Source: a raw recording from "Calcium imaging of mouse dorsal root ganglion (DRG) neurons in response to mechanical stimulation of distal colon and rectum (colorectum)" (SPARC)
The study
The authors harvest mouse colorectum with its spinal nerves and T12 to S1 DRGs, keep them connected in warm Krebs solution, and record DRG neurons while the colorectum is distended, sheared by fluid flow or exposed to chemicals. The collection was made to characterise colorectal afferents' chemosensitivity and map their positions across ganglia.

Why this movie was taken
It is one of many recordings, not chosen for what it shows. It films the L1 DRG of mouse 20200206 (female, 16.7 weeks, saline group) in widefield. VGLUT2 sensory neurons express GCaMP6f (brighter when calcium rises). The stimulus, read from the file name, is mucosal shear; onset is not recorded. Only a small share of a ganglion's neurons serve the colon. Top: fluorescence, reduced in size. Bottom: same field, aligned and lightly smoothed, showing each spot's rise over baseline relative to its surroundings (black none, white 5%). It hides field-wide changes; focus shifts, movement or debris can light it up, and rings or crescents during shifts are probably dust. 175 frames, 0 to 34.8 s, one kept in 12, so brief events can be missed. The record's frame rate and pixel size do not fit this file; scale unknown.

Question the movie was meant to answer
Do any neurons in this ganglion change calcium during the shear recording, and if so which, when and for how long?

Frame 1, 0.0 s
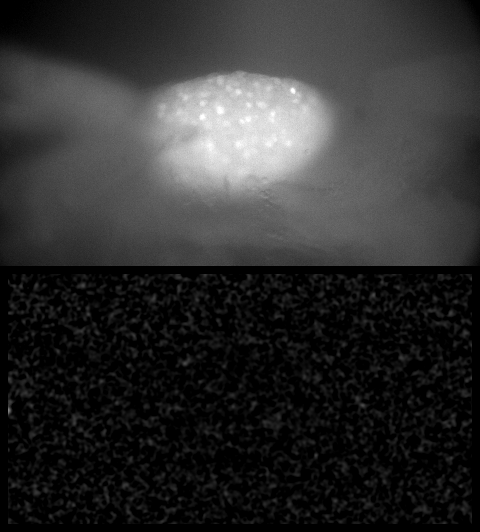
The L1 ganglion holds the cell bodies of sensory neurons, each with one axon that splits into a branch toward the periphery and a branch into the spinal cord. A few of these neurons probably reach the colorectum; in mice, thoracolumbar colonic afferents travel mainly through the lumbar splanchnic nerve. When flow shears the mucosa, mechanosensitive endings can depolarise, directly or through signals from the epithelium, and fire. Spikes that invade the soma open voltage-gated calcium channels, and GCaMP6f brightens; because calcium clears more slowly than a spike lasts, a burst should appear as a fast rise with a slower decay. The experiment asks which somata, if any, do this during shear.

The ganglion now appears quiet. Dozens of round VGLUT2 somata stand out over a diffuse glow from deeper, unfocused cells and fibres, while the tapering band at one end is probably nerve or root. Some somata are much brighter than others, but resting brightness mixes GCaMP6f expression, resting calcium and depth, so it does not identify active cells. The rise-over-baseline map shows only fine speckle across ganglion and surroundings alike, with no soma-sized spot clearly above it. Whether shear has begun is unknown.

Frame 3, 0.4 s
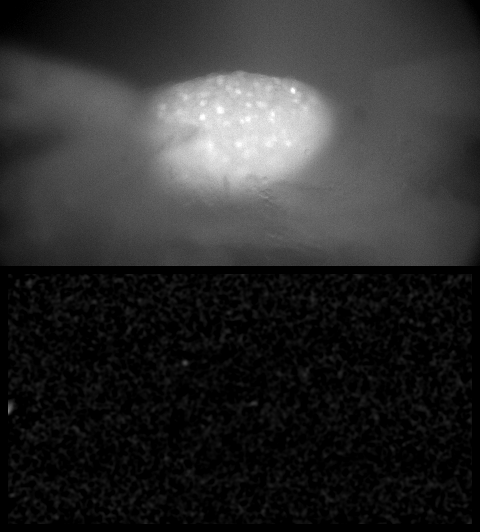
One small neuron in the ganglion, on the flank nearer the tapering band, may be holding slightly raised calcium. A compact, soma-sized spot on the rise map matches the position of a visible VGLUT2 cell body and stays there through the interval, at roughly one to two percent over baseline. A faint patch was already present at this place at the start, so my earlier "quiet" should be softened: its onset may predate the movie.

A small, steady elevation could reflect low-rate firing or the tail of an earlier burst, but a slight focus change over a bright cell could look the same. Nothing yet ties it to shear or to the colon.

A fainter, elongated mark near mid-ganglion is not clearly a soma, and the signal at the field's margin lies outside the ganglion, so it is probably an edge effect. The other somata show no clear rise.

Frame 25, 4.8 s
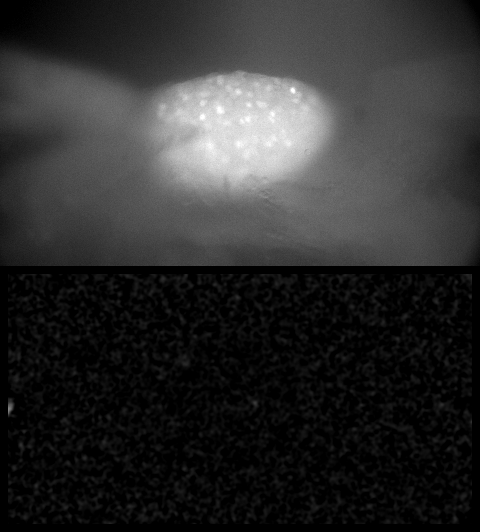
A second VGLUT2 neuron probably fires one or two short bursts. Its faint, blurred soma lies near the brightest one, toward the end of the ganglion away from the tapering band. Its fluorescence rises to about 1.5% over its surroundings at 1.2 s, eases, reaches about 2% at 2.6 s and is back at baseline by 4.0 s. Spikes adding calcium faster than it is cleared, followed by extrusion over a second or so, would produce this. Tissue movement is an unlikely source, because the ganglion hardly shifts during these seconds and no other soma rises with it. The same cell makes similar small transients in other recordings of this ganglion, during distension and during shear, so it is probably active on and off and need not be answering a stimulus.

The first candidate neuron did not hold its elevation, as I had suggested; it slides slowly toward the noise without any burst, so bleaching or a slight focus change explains it better than steady firing. The other somata show no convincing rise, and nothing here marks the start of shear.

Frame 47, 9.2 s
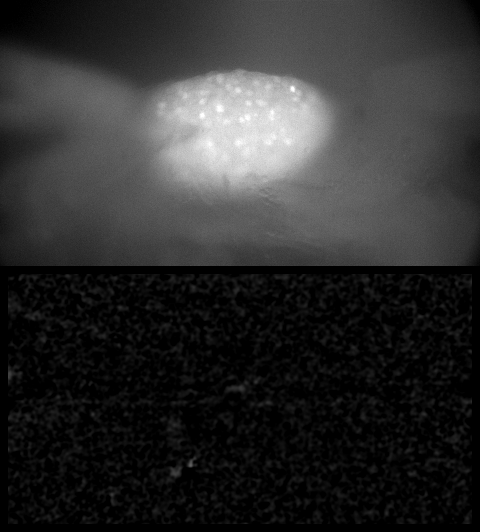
No VGLUT2 neuron in the ganglion shows a convincing calcium rise over this interval; what begins is mechanical. The ganglion lies still until about 6 s, then is jerked toward its free upper edge at 6.2, 6.8 and 7.8 s, and a larger displacement is building at 9.2 s. The 7.8 s jerk moves it about a quarter of a small soma's width. The first candidate's faint blur is lost just as this movement starts, which suits a change of position better than an end to firing, and the second, near the brightest soma, does not return.

At 9.2 s several marks appear together on the rise map: a streak across mid-ganglion, a diffuse patch at the flank near the tapering band, and a bright pair at or just outside the lower border. Their elongated shapes and border positions suit a shift or tilt better than firing somata. Flow onset or contraction of the attached gut could tug the nerve this way, but that is a guess, and another shear recording from this ganglion shows no such jerks. A rise that persists in a round soma after the tissue settles would argue for real activity.

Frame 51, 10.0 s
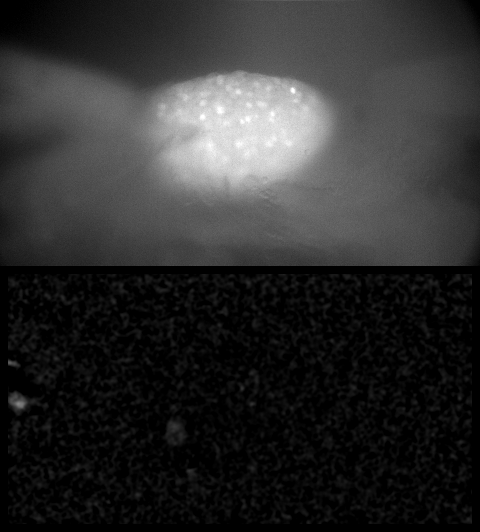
One mid-ganglion VGLUT2 neuron probably raises its calcium while the ganglion springs back from its largest displacement so far. The tissue peaks at 9.4 s and is back in place by 9.8 s, and with it go the pair at the lower border and most of the mid-ganglion streak, which supports movement as their cause. The streak, however, shrinks to a compact fleck over the smaller soma of a close pair at 9.6 to 9.8 s. That cell stays one to two percent brighter than it was before the jerk, while its larger neighbour does not change. A few spikes could do this, perhaps set off by the tug on the nerve, though a lasting small tilt is not excluded.

The diffuse patch at the lower flank near the tapering band also outlasts the shift and becomes an oval from 9.6 to 10.0 s, only a percent or two over baseline. It is wider than the sharply focused VGLUT2 somata and matches no distinct cell body, so a deeper neuron blurred by scatter could produce it, but so could a tilt of the glowing flank or dust.

The stronger pair at the field's margin from 9.8 s lies outside the ganglion and flanks a dark gap, as a moving tissue edge would.

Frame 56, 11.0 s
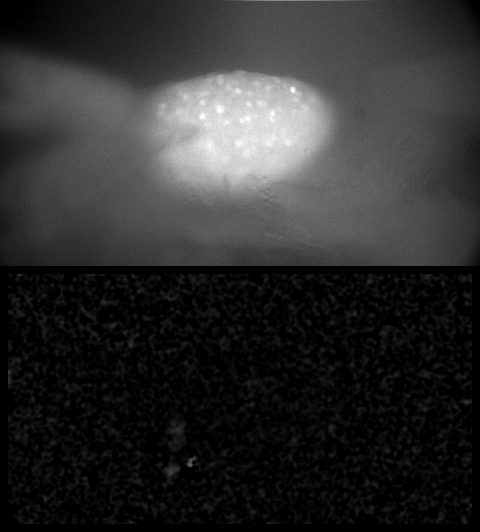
The mid-ganglion neuron's small rise is ending, and the patch on the lower flank near the tapering band is fading too. The neuron's fleck is still faintly present at 10.4 s and is lost by 10.8 s with the tissue back near its rest position, as calcium clearance after a few spikes would allow.

The patch now fits tissue movement better than a firing neuron. It stays in place, but from 10.4 s it dims and stretches along the flank, and by 11.0 s it is a ragged smear. Calcium being pumped out of a deep soma could give a fade over about a second, but the cell should dim without changing outline; a glowing flank tilting or refocusing could do both. That weakens the deep-neuron reading I raised at 10.0 s without excluding it.

The marks at the field's margin fade to almost nothing by 10.8 s, while two small ones appear from 10.8 s at or just outside the ganglion's lower border. One is jagged and lies over wrinkled surface tissue, so the preparation is probably still settling or being tugged. No other soma shows a convincing rise, and no shear response is evident.

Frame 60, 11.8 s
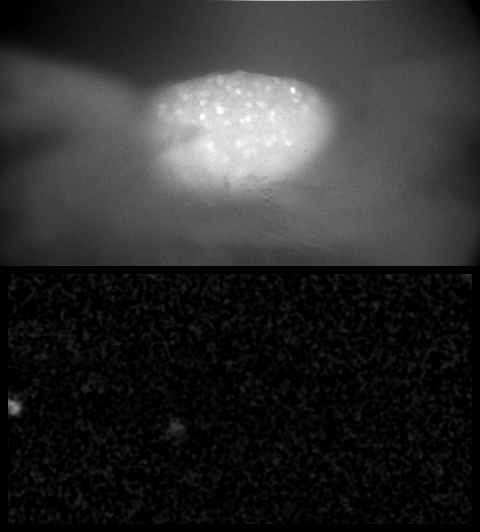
The ganglion is probably still being moved or refocused, with no clear firing in its VGLUT2 somata. The marks at the lower border fade at 11.4 s and are nearly gone by 11.6 s. As they go, the patch on the lower flank near the tapering band draws back from a ragged smear into a small compact blur, still only about one percent over baseline, and a stronger spot appears outside the ganglion at the field's margin at 11.6 s and brightens by 11.8 s.

Much the same order was seen from about 9.2 to 10.0 s, so the patch seems to follow the tissue's position, which further weakens the deep-neuron reading. A second small burst in a deep cell could also brighten it, but would not explain the changes at the border and margin. Two similar episodes about two seconds apart could reflect pulsing perfusion or gut contraction tugging the nerve, though that is a guess. Nothing identifies a shear response.

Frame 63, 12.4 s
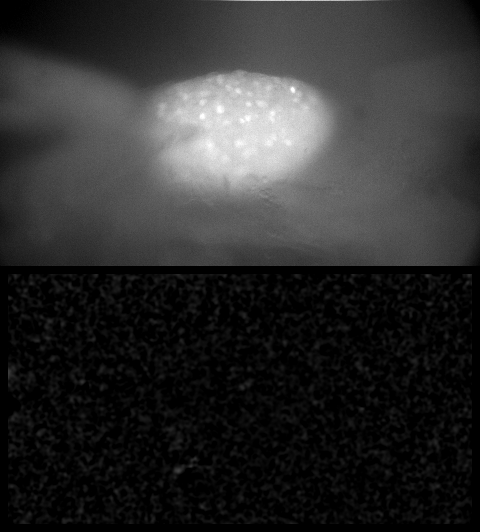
The ganglion is probably going through another small cycle of displacement, and no VGLUT2 soma shows a convincing calcium rise. The spot outside the ganglion at the field's margin stays strong to 12.0 s, then nearly vanishes by 12.2 s. The patch on the lower flank near the tapering band spreads and fades with it, barely above the speckle by 12.4 s, as a small jagged mark returns at the lower border. The same order followed the first episode, between 10.0 and 11.0 s.

This repeat makes a deep firing neuron less likely as the source of the patch. Calcium clearance could dim one cell within this time, but would not make tissue outside the ganglion change in step. A rhythmic tug from perfusion or the gut remains a guess, since two cycles are too few to establish a rhythm. A faint fleck near a mid-ganglion soma at 12.4 s is no stronger than the noise, so no shear response is evident.

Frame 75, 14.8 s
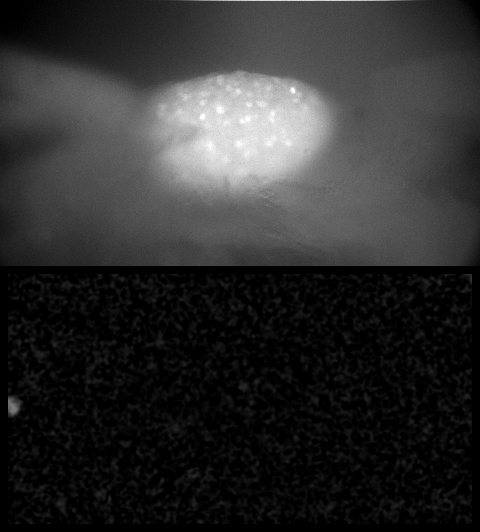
The mid-ganglion VGLUT2 neuron probably has slightly raised calcium again while the ganglion is tugged about every 1.3 s. The tissue jerks toward its free upper edge at 12.6 and 14.0 s, with marks at the lower border, and the spot outside the ganglion at the field's margin peaks as it rebounds, near 13.4 and 14.8 s. Flow pulses or gut contraction are possible drivers, but that is a guess.

The mid-ganglion fleck I dismissed at 12.4 s deserves another look. It lies over the smaller of two touching VGLUT2 somata, holds at about one percent from 12.8 to 13.8 s, disappears with the 14.0 s jerk and is faintly back from 14.4 s. Each jerk briefly dims this cell, as it does several sharply focused somata, so displacement hides its signal and does not create it. Its larger neighbour shows no change. A few spikes are therefore likelier than motion, though the rise is very small. In a recording of this ganglion during distension, the same small soma changes by several percent, which also suggests a genuinely active cell.

The lower-flank patch is most compact at 14.0 to 14.4 s, when the margin is nearly dark, so it does not simply follow that spot as I had argued. Its source is still unresolved, and no shear response is evident.

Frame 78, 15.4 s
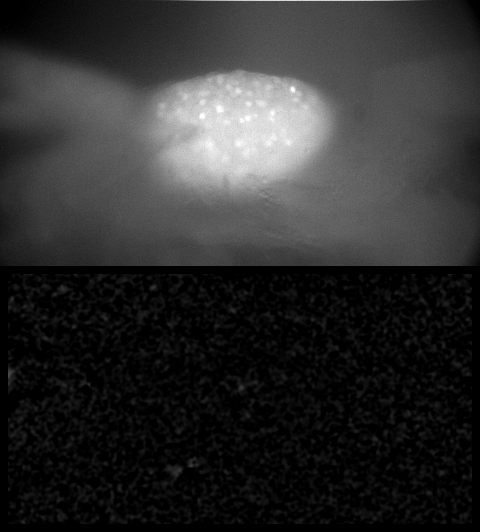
The mid-ganglion neuron probably keeps a very slight calcium elevation as the ganglion enters another tug. The fleck over the smaller soma of the close pair stays in place from 14.8 to 15.4 s, at under one percent, while the neighbouring soma stays level. Because the margin and border marks trade places over the same interval, movement does not explain it easily; calcium lingering after a few spikes, or slow ongoing firing, would.

The spot outside the ganglion at the field's margin fades from 14.8 to 15.2 s, and the paired lower-border marks return at 15.4 s, 1.4 s after their last peak, as the tissue again starts toward its free upper edge. This strengthens the case for recurrent tugging, though not for any particular driver. The lower-flank patch is lost by 15.2 s. No VGLUT2 soma shows a clear, strong rise, so a shear response is still not evident.

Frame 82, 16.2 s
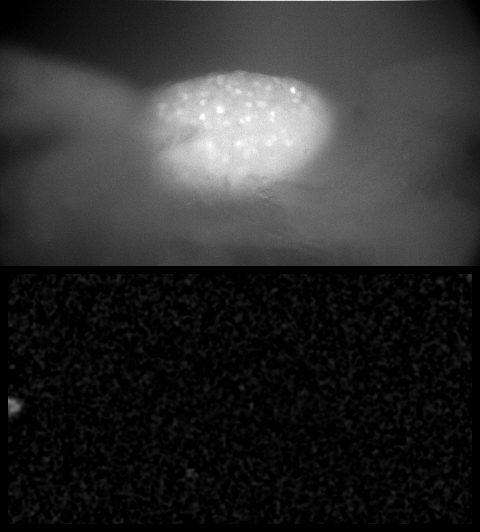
The mid-ganglion neuron's slight calcium rise continues through another tug of the ganglion. The tissue peaks toward its free upper edge at 15.6 s and is back by 15.8 s, when the paired marks at the lower border are gone. The fleck over the smaller soma of the close pair dims at the jerk, is at its strongest of this interval, about two percent, at 15.8 s once the tissue is back, and weakens through 16.0 s to a faint point at 16.2 s. A change that is clearest when the ganglion is in its rest position is better explained by calcium than by displacement. The weakening may be clearance after a few spikes, but the values are close to noise.

The spot outside the ganglion at the field's margin appears at 16.0 s and is strong at 16.2 s, about 1.4 s after its last peak. The tugs have so far been 1.2 to 1.6 s apart since 11.4 s. A pulsing drive fits that roughly, but the source remains a guess. No other soma shows a convincing rise, and no shear response is evident.

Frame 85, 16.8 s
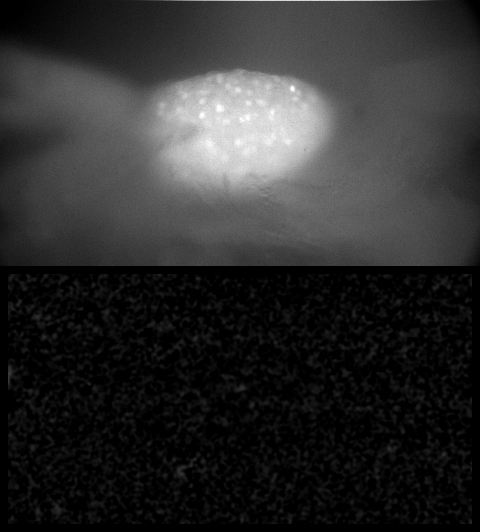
The ganglion makes another turn of its mechanical cycle, and the mid-ganglion neuron's calcium stays at most slightly raised. The spot outside the ganglion at the field's margin fades sharply by 16.4 s, leaving only a thin strip by 16.6 s. At 16.8 s the VGLUT2 somata sit nearest the ganglion's free upper edge, displaced by about a quarter of a small soma's width, and a jagged mark returns just beyond the lower border. This jerk comes 1.2 s after the previous one.

The fleck over the smaller soma of the close pair is too faint to separate from speckle for most of this interval, and the cell is slightly dimmer at 16.6 and 16.8 s as the tissue moves. That again argues against displacement as the source of its earlier brightening, but these frames add no new sign of firing. No other soma shows a convincing rise, so no shear response is evident.

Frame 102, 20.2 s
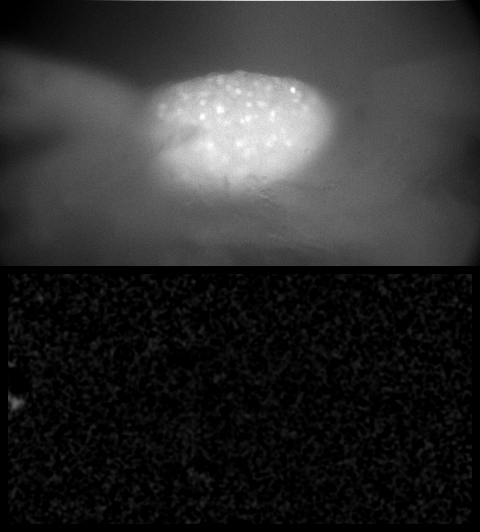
The mid-ganglion VGLUT2 neuron, the smaller of the close pair, now gives its best evidence so far for a small calcium rise. It brightens as soon as the tissue returns at 17.0 s, becomes a compact, soma-sized spot from 17.8 s, holds at one to two percent through 18.6 s and is back at baseline by about 19.2 s. A short burst of spikes, with calcium then cleared over about half a second to a second, would fit. The spot spans the jerk at 18.0 s and persists after it, yet when the tissue is jerked further at 19.6 s the cell dims. The neighbouring soma stays level throughout. Displacement therefore cannot explain the rise, although a focus change confined to this cell is not strictly excluded.

The tissue keeps jerking, at 18.0 and 19.6 s, with the lower-border marks and the signal at the field's margin still alternating. The lower-flank patch spreads diffusely at 17.4 to 18.0 s and fades, more like shifting tissue glow than a soma. Nothing ties the neuron's possible activity to shear.

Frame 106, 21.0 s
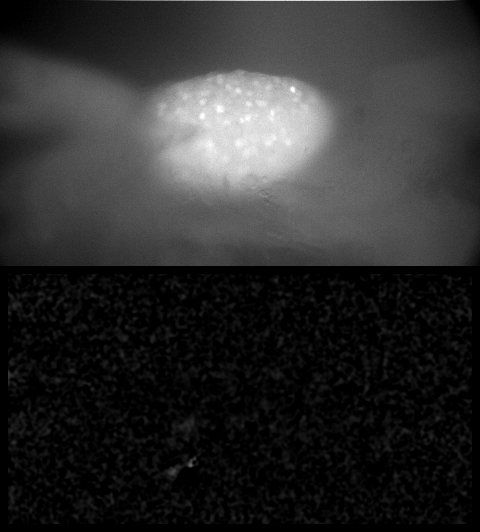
The ganglion is probably swinging through another turn of its mechanical cycle, and no VGLUT2 soma shows a convincing calcium rise. The spot outside the ganglion at the field's margin fades from 20.2 to 20.6 s. The paired marks then return just beyond the lower border at 20.8 s and brighten by 21.0 s, as the tissue starts again toward its free upper edge. They lie over wrinkled surface tissue beside a newly dark area, as expected when a textured edge shifts and not when a cell fills with calcium.

The lower-flank patch reappears faintly at 20.6 s and stays broad and dim to 21.0 s, alongside the border marks. It still has no soma-like outline, so moving tissue glow remains likelier than a deep firing neuron.

The mid-ganglion neuron stays at baseline. Its slight elevation, present on and off between jerks since 12.8 s and strongest near 18 s, has therefore ended, as it should if a few spikes had raised its calcium and then stopped. No shear response is evident.

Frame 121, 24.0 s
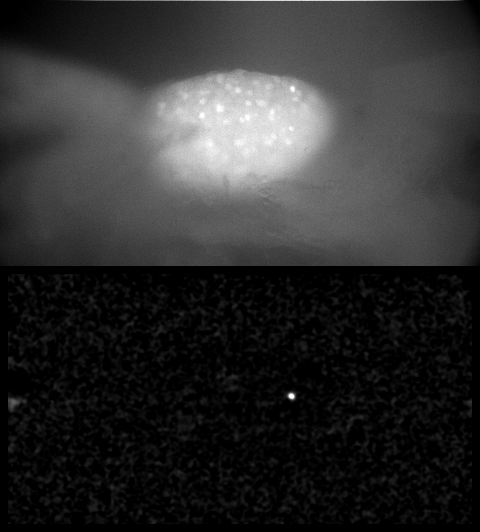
One small VGLUT2 neuron is now almost certainly firing. It lies between mid-ganglion and the end away from the tapering band, deeper into the ganglion than the brightest soma, where no distinct cell body could be seen at rest. It starts to brighten at about 21.2 s and creeps to about 3% by 22.4 s. Between 22.8 and 23.6 s it jumps from about 3% to 10%, passing the map's 5% ceiling at 23.2 s, and then holds near that level to 24.0 s, with the soma now distinct in the raw fluorescence. A few spikes followed by a dense burst or train, with calcium entering faster than it is cleared, would produce this slow start and steep step.

The tissue jerks at 21.4 s and is moving again at 24.0 s, but the steep step falls between these displacements and the cell keeps its gain through both. That meets the test I set at 9.2 s: a persistent rise in a round soma. The earlier candidates are much smaller.

Shear could be driving this neuron, but with onset unknown, spontaneous firing or tugging on its axon could too. It stays silent in three other recordings from this ganglion, one of them with shear at another focal depth. No other soma clearly joins it.

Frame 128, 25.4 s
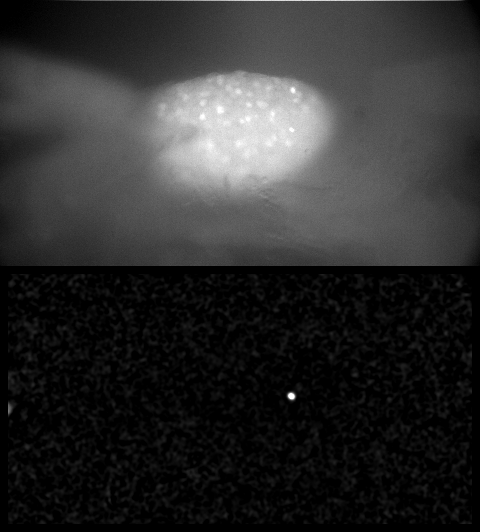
The small VGLUT2 neuron takes on more calcium and is probably still firing. Its spot stays at the map's 5% ceiling throughout, but in the raw fluorescence the soma climbs further, from about 10% over its surroundings at 24.0 s to about 14% by 25.0 to 25.4 s. If firing had stopped near 24.0 s, extrusion and uptake into stores should by now be dimming the cell; a second burst or a continuing train fits better. The brightest part of the soma is close to the recording's own limit, so the real increase may be larger.

Part of this climb may be recovery from movement, because the ganglion makes one of its largest displacements, peaking at 24.4 s, 3 s after the previous one, and settles back by 24.8 s. The gain persists after the tissue settles, so movement does not account for it. The interval between jerks has doubled, so the steady 1.4 s rhythm I had argued for does not hold. No neighbouring soma joins in, which suits the activation of one afferent, but whether shear is the cause remains unknown.

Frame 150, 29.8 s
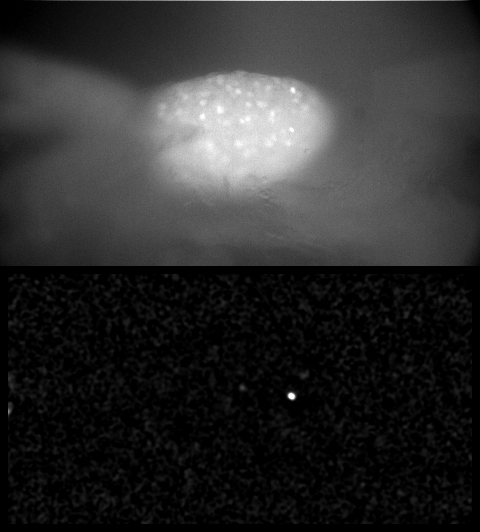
The small VGLUT2 neuron is probably still firing, because its calcium has now stayed high for more than six seconds. Its raw fluorescence holds near 14% over its surroundings through the whole interval, with its brightest part at the recording's limit. After a single burst, calcium extrusion and uptake into stores should usually have lowered the signal by now, so continuing spikes are the likelier explanation.

Three other cells change too, each by only a few percent. A broad spot toward the lower border, matching no sharp soma, reaches about 1.5% at 26.4 to 27.2 s and fades by 27.6 s. The small mid-ganglion soma of the close pair dips by about 3% from 26.0 to 27.0 s, then recovers and is about 1% above baseline by 28.8 s, while its touching neighbour stays level; a pause in ongoing firing, followed by more spikes, could do this. From about 28.0 s the neuron near the brightest soma, which had its own transients at 1 to 3 s, rises again, to 2% at 28.8 s, and eases to about 1% by 29.6 s.

After a last weak jerk at 27.0 s the ganglion lies still, so movement is an unlikely source of the later changes. Without the shear onset, the sustained firing cannot be assigned to it.

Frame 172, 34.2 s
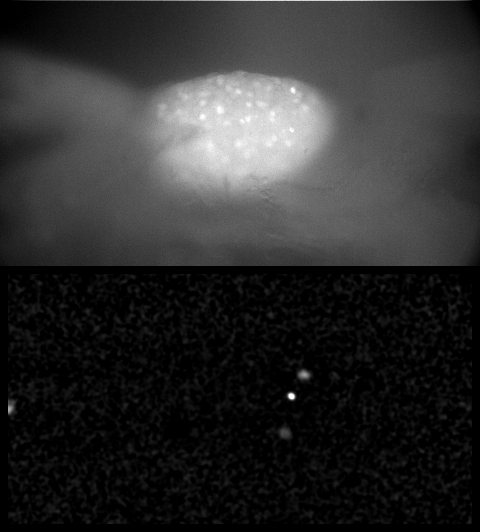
Several neurons are now active together while the ganglion lies still. The neuron near the brightest soma, between the strong responder and the ganglion's far end, climbs from about 1.5% at 30.0 s to 3% or more from 31.6 s and is near 3.5% by 34.0 s. It is the same cell that had transients at 1 to 3 s, so this is renewed activity, larger and longer than before. The broad spot toward the lower border returns at 31.2 s, peaks near 2.5% at 33.2 s and eases; it too had risen earlier, at 26.4 to 27.2 s. Both are broader than the small responder and match no sharp cell body, which suits deeper neurons blurred by scatter. Slow focus drift is unlikely to single them out, though the lower one stays the weaker case.

The mid-ganglion soma reaches its highest level of the movie, about 2.5% at 30.4 s, and falls back toward baseline by about 33 s, a rise and clearance over several seconds in one cell beside an unchanged neighbour.

The small responder stays at the map's ceiling, but its raw fluorescence falls from about 14% to about 12%, so calcium is coming down slowly, as reduced firing or adaptation would allow. Overlapping activity in several cells would suit a sustained stimulus such as shear, though without an onset time that is a guess.

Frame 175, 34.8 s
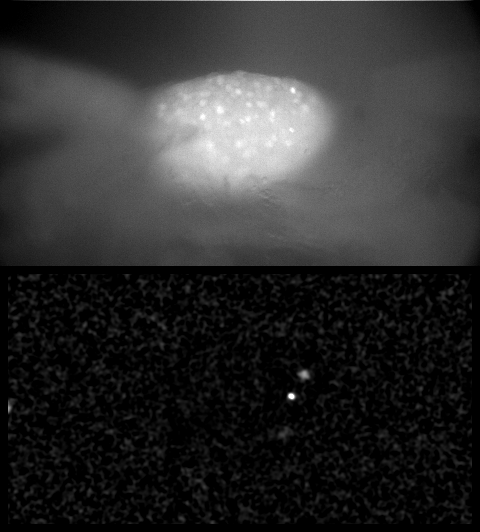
The small VGLUT2 neuron still has high calcium when the recording ends, so it is probably still firing, but less than at its peak. Its raw fluorescence remains near 12 to 13% over its surroundings, down from about 14.5% near 27 s, a slow fall that clipping of the brightest part of the soma may understate. The neuron near the brightest soma, toward the ganglion's far end, is at its highest, close to 4%, which supports continuing spikes.

The spot toward the lower border keeps a one-to-two-percent rise to 34.6 s and looks weaker and ragged at 34.8 s. Speckle grows across the whole map in that last frame, so this need not mean that calcium is clearing. The small mid-ganglion soma is back at or below baseline.

The movie therefore shows one strong responder, two weaker cells whose calcium rises and falls, and one doubtful deep source. The strong one begins late and never recovers; the others had already changed earlier. In three other recordings of this ganglion the strong responder stays silent, while the cell near the brightest soma is active in all of them. Shear is thus one possible cause for the first and a poor explanation for the second; without an onset time, spontaneous firing or tugging on axons remains possible.

